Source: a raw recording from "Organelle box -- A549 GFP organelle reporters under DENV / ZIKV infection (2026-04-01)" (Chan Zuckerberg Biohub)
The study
Live A549 human lung adenocarcinoma cells, each well carrying one GFP-tagged organelle marker (SEC61B, TOMM20, EEA1 or CLTA), were imaged in 3D every 6 h on a spinning-disk confocal, in wells left uninfected or given dengue or Zika virus.

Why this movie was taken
It is one field of a systematic collection, not chosen for what it shows. For CLTA there are 17 Zika (wells D5, D6), 18 dengue (D3, D4) and 17 uninfected (D1, D2) fields. Left: GFP-CLTA, marking clathrin-coated vesicles, as a maximum projection that may not span the cells' full depth; reduced in size, gamma 0.7, brightest parts can saturate. Right: the same field in label-free phase, one plane. 0.352 µm per pixel. Four frames, at 0, 6, 12 and 18 h after the first; filming began a few hours after virus was added, exact time and dose not given. No channel shows which cells are infected. Cells can move, divide or detach unseen between frames. Bleaching, drift and focus are uncorrected; fields of one well may overlap and are not independent replicates.
Question the movie can be used to ask: do the CLTA signal, cell shape or cell cover change over 18 h in a Zika-virus well, and does any change differ from uninfected or dengue wells?

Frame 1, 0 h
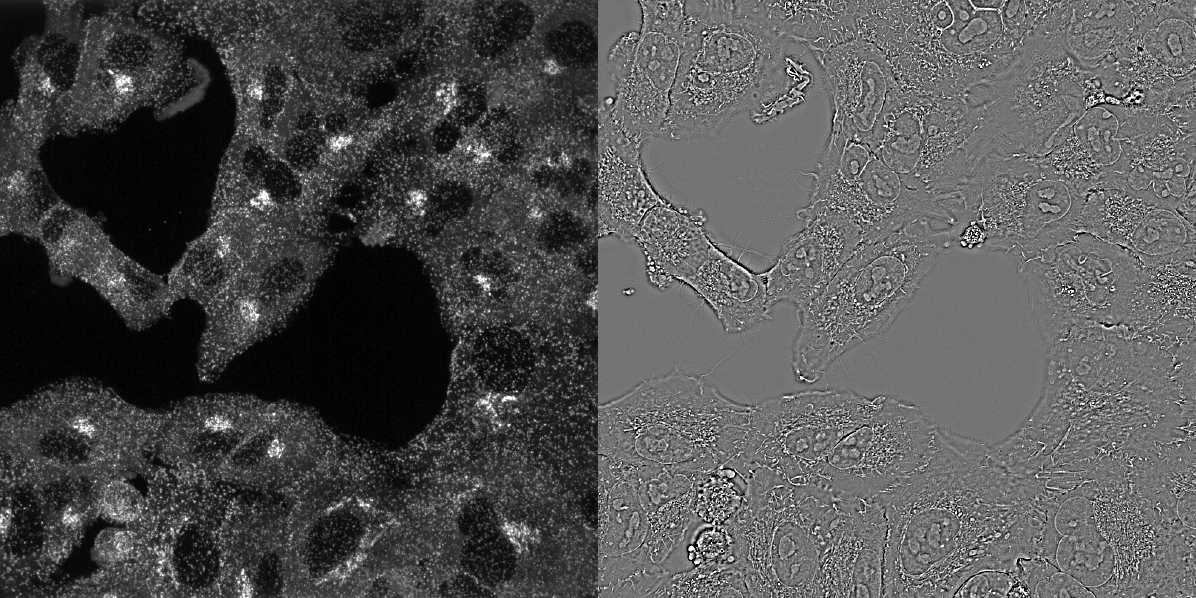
These A549 cells are lung epithelial cells running constant clathrin traffic. Clathrin triskelions, whose light chain a (CLTA) carries the GFP, assemble into coats that bud vesicles from the plasma membrane and from the trans-Golgi network and endosomes, then disassemble back into a cytosolic pool. All three pools seem visible: fine puncta scattered across each cell, probably mostly surface pits and vesicles; a dense cluster beside most nuclei, where Golgi and recycling membranes normally gather; and a diffuse cytosolic haze. Nuclei exclude the haze, and the puncta over them probably lie on membrane above or below.

Zika has been shown to enter cells by clathrin-mediated endocytosis, replicate on ER membranes and mature through the Golgi, so later infection could disturb the juxtanuclear cluster, the cytosol or cell survival. Entry by the original inoculum has probably largely passed.

For now the culture looks mostly healthy. Spread cells with intact nuclei and clear nucleoli form a sheet with cell-free gaps, and one tapered cell extends into the largest opening. In one cell near the lower edge, clathrin lines the nucleus rather than forming a compact cluster. A few rounded, granular bodies are probably dying cells or remnants; nothing here ties them to virus.

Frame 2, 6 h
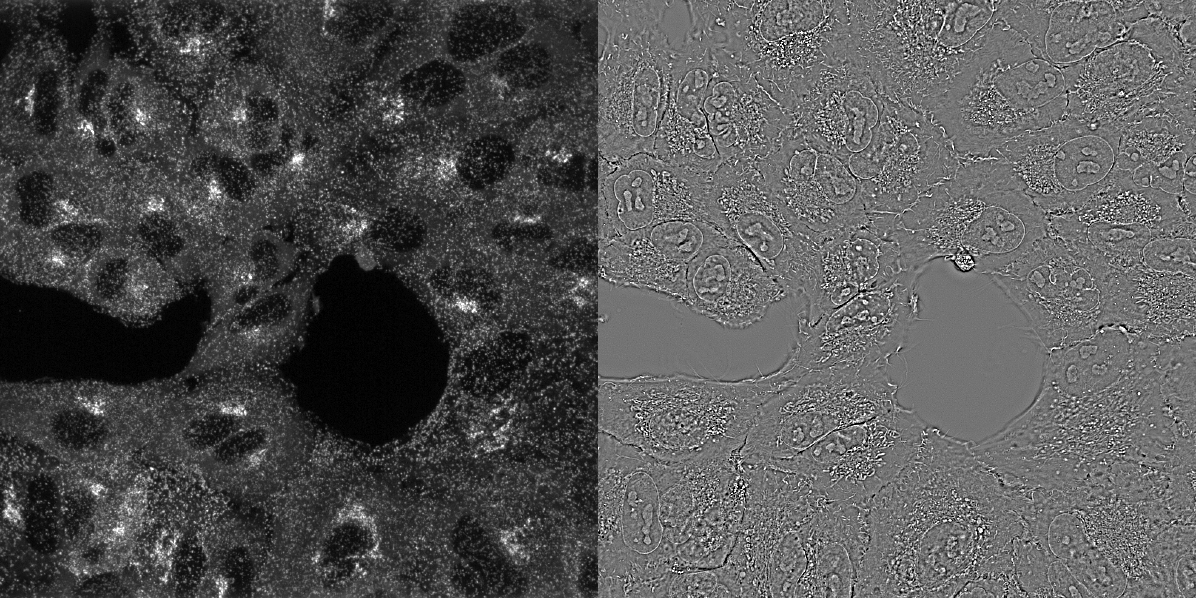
The sheet is closing its gaps, as motile A549 cells do when they have free substrate; cell-free area falls from about 19% to 10% of the field. Cells now fill the upper opening, which was about 55 µm across, and a bridge of cells occupies the place where the tapered cell pointed, joining the lower sheet and splitting the large opening in two. Spreading and migration, probably driven by actin protrusion, could explain this. Division may have added cells, but six-hour gaps hide it. The right-hand opening is now rounder because the bridge encloses it. Its left margin is ruffled, whereas its right margin is smooth and concave and has advanced by only about a micrometre, as a border under contractile tension might, though nothing here reports actin.

Clathrin organisation is largely preserved: surface-like puncta remain dense and most cells keep a juxtanuclear cluster. Near the lower edge, clathrin still curves around one nucleus. One large cell beside the right-hand opening, whose clathrin cluster was already drawn out into open strands at 0 h, still has a loose cluster, so this is not a new dispersal. The two rounded bodies at lower left are gone, probably detached or cleared, but a small granular body with smooth CLTA haze stays attached to the upper rim of the right-hand opening. There is no widespread cell loss, and infection remains unreadable here.

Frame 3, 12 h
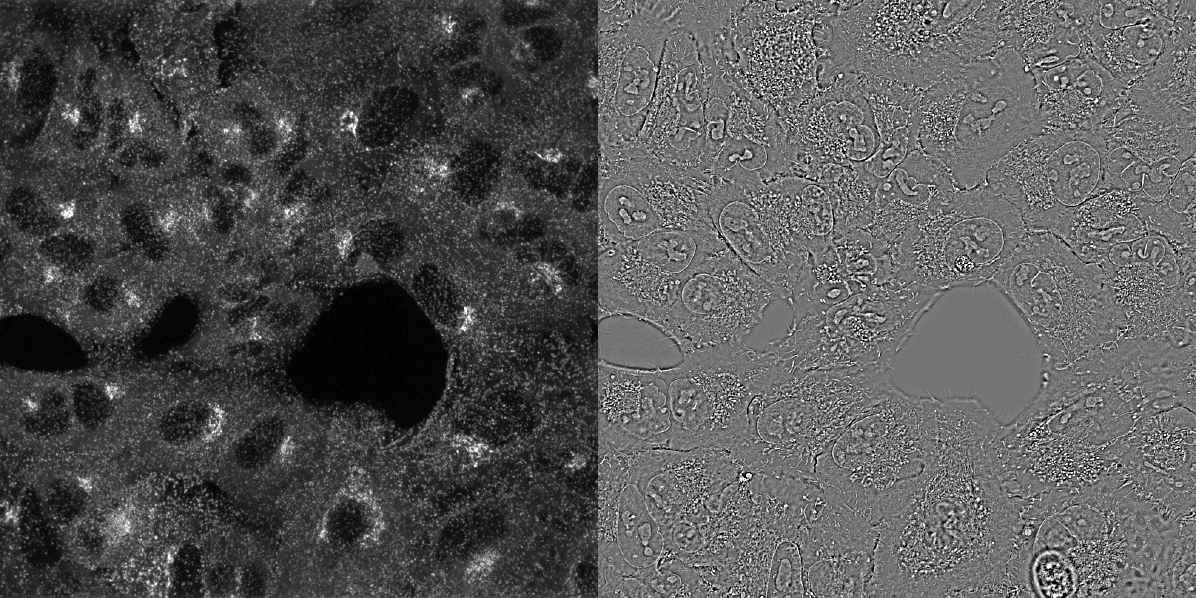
The sheet is still closing its free space by cell spreading. The lobed cell front above the left-hand opening has met the lower sheet across a gap of roughly 20 µm, mostly by its own advance while the lower border rose a few micrometres, pinching that opening into two small remnants. The join has only faint haze and sparse puncta, as expected of a thin, spread cell margin. The left-hand opening has lost about two thirds of its area. The larger one has lost about a quarter, mainly from above and below, while its right border barely moves. Uneven advance by individual cells gives it an angular outline. Along the static right border, CLTA signal lines up in strands parallel to the edge; these could be membrane folds, or clathrin aligned along adhesions or contractile bundles, and no actin marker separates these readings.

Two cells in the lower sheet have moved apart, and two nuclei now sit near where one lay to their left, through division or migration.

Clathrin pools remain: dense puncta, mostly compact juxtanuclear clusters, and the persistent perinuclear ring in one lower cell. The small granular body formerly on the rim now overlies the edge of a nucleus inside the sheet, as if overgrown or engulfed. A new rounded, refractile body at lower right has no matching bright CLTA signal. It is probably a dying or detached cell above the sheet, and it is not evidence of infection.

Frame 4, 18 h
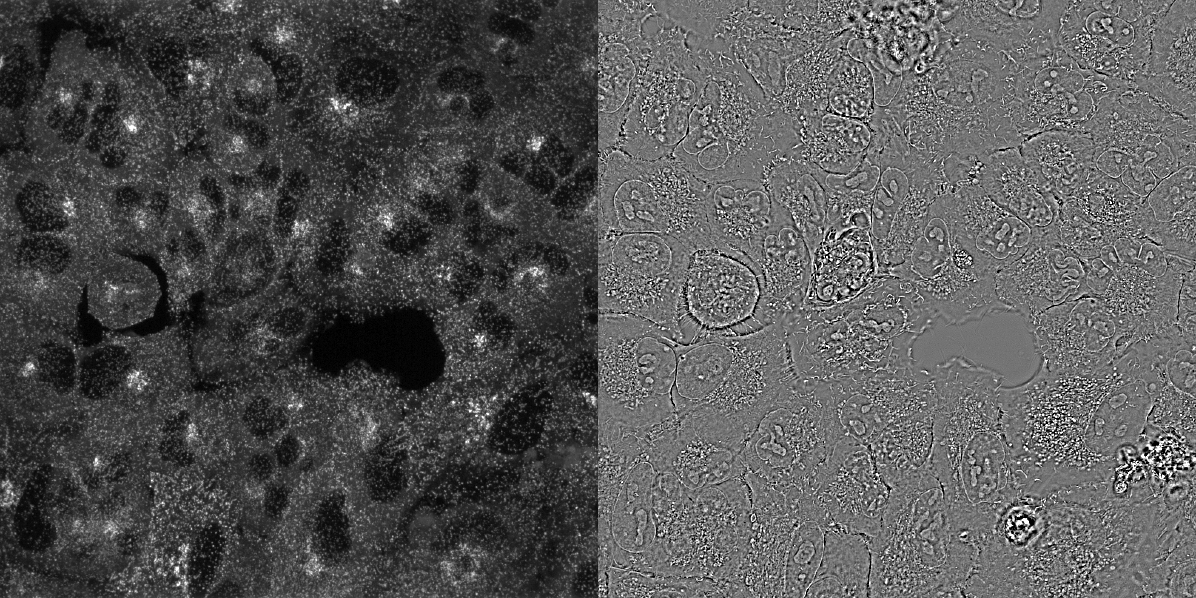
The sheet has nearly finished closing its free space, with about 2% of the field still open. The two left-hand remnants are gone, and the larger opening has shrunk from about 48 to 27 µm in height, less than half its earlier area. Cell fronts above and below still do most of the work, with some advance from the left, while the right border barely moves.

Beside the former left remnants, one cell, probably the one whose lobe met the lower sheet, has rounded up to about 27 µm and pulled away from its neighbours, leaving a crescent gap crossed by fine strands, probably retraction fibres. It has no clear nuclear outline or shadow, so clathrin haze and puncta fill its interior around a brighter central streak. This fits mitotic rounding after nuclear envelope breakdown; CLTA is known to concentrate at spindles (PMC2994903), but the streak could also be remaining Golgi membrane. Early detachment cannot be excluded.

Close by, a second cell has contracted into a compact, sharply bordered body packed with large round inclusions. It has dim CLTA haze and no bright cluster, so it looks more like a dying or heavily vacuolated cell than a mitotic one.

Elsewhere puncta and juxtanuclear clusters persist, although I can no longer follow the perinuclear-ring cell. New refractile clumps at the upper and right edges and a rounded body at lower right suggest some death, but cover is still increasing. Nothing in this field alone ties these changes to Zika.

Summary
A549 cells use clathrin to bud vesicles from the plasma membrane, Golgi and endosomes, then recycle the coats through a cytosolic pool. GFP-CLTA shows this organisation throughout as scattered puncta, juxtanuclear clusters and diffuse haze. The largest change is in the sheet, which closes its free space from about 19% of the field at 0 h to 10, 5 and 2% at 6, 12 and 18 h. By 6 h cells fill the upper opening, and a bridge divides the rest. By 12 h a cell front reaches the lower sheet, leaving two small left-hand remnants, which are gone by 18 h. The remaining opening shrinks from about 48 to 27 µm in height between 12 and 18 h, with its upper and lower borders advancing while its right border barely moves. Uneven spreading and migration probably drive this, with an unknown contribution from division. Two rounded bodies at lower left are gone by 6 h, a small granular body on a cell rim persists, another body appears at 12 h, and refractile clumps and a contracted, inclusion-filled cell are present at 18 h, so some cells probably die while cover still rises.

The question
Cell cover clearly increases, and this is not Zika-specific: free area fell from 35 to 9% and 32 to 4% in two uninfected fields, 23 to 4% and 30 to 6% in two other Zika fields, and 48 to 28% in one dengue field that began sparser. CLTA also shows no Zika-specific change. Here the typical cellular level stays steady and puncta density falls only slightly (about 131 to 123 per 1,000 µm²). The area of bright clusters falls from about 4.0 to 2.4% of cell area, but it falls by a similar proportion in the uninfected fields, so crowding, bleaching or focus is a likelier cause than virus. Cell shape offers the one possible difference: by 18 h, large refractile clumps or rounded bodies lie on the sheet in all three Zika fields and the dengue field, and I see no comparable large clumps in the two uninfected ones. That hints at virus-associated death, but six fields, unmarked infection, differing cell density and weaker phase contrast in one control make it a lead, not a result. Closure argues against widespread cell loss by 18 h. In other work, ordinary A549 cells kept their confluence for six days after low-dose Zika (PMC7349056), so sparse death and intact cover would not be surprising.

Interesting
1. At 18 h one cell rounds up, probably on retraction fibres, with no clear nuclear outline and a central CLTA streak. Mitosis with spindle-bound clathrin is plausible (moderate confidence); early detachment remains possible. DNA and tubulin dyes with imaging every few minutes would decide.

2. One lower cell keeps clathrin around its nucleus at 0, 6 and 12 h instead of in a compact cluster. This could be a dispersed Golgi or redistributed endosomes. The pattern is clear but its cause is unknown, and its presence at 0 h gives no link to infection. Golgi and endosome markers plus Zika envelope staining could test this.

3. A small granular body with smooth CLTA haze sits on the rim of the right-hand opening at 0 and 6 h, over the edge of a nucleus at 12 h and inside the sheet at 18 h. A neighbour may have engulfed a cell fragment (low to moderate confidence), or simply grown beneath it. Full z-stacks and a lysosome dye would tell. By contrast, the patch of dense, bright puncta at lower left was already there at 0 h, before the rounded bodies vanished, so higher CLTA expression or overlapping cells explain it better than clearance of those bodies.

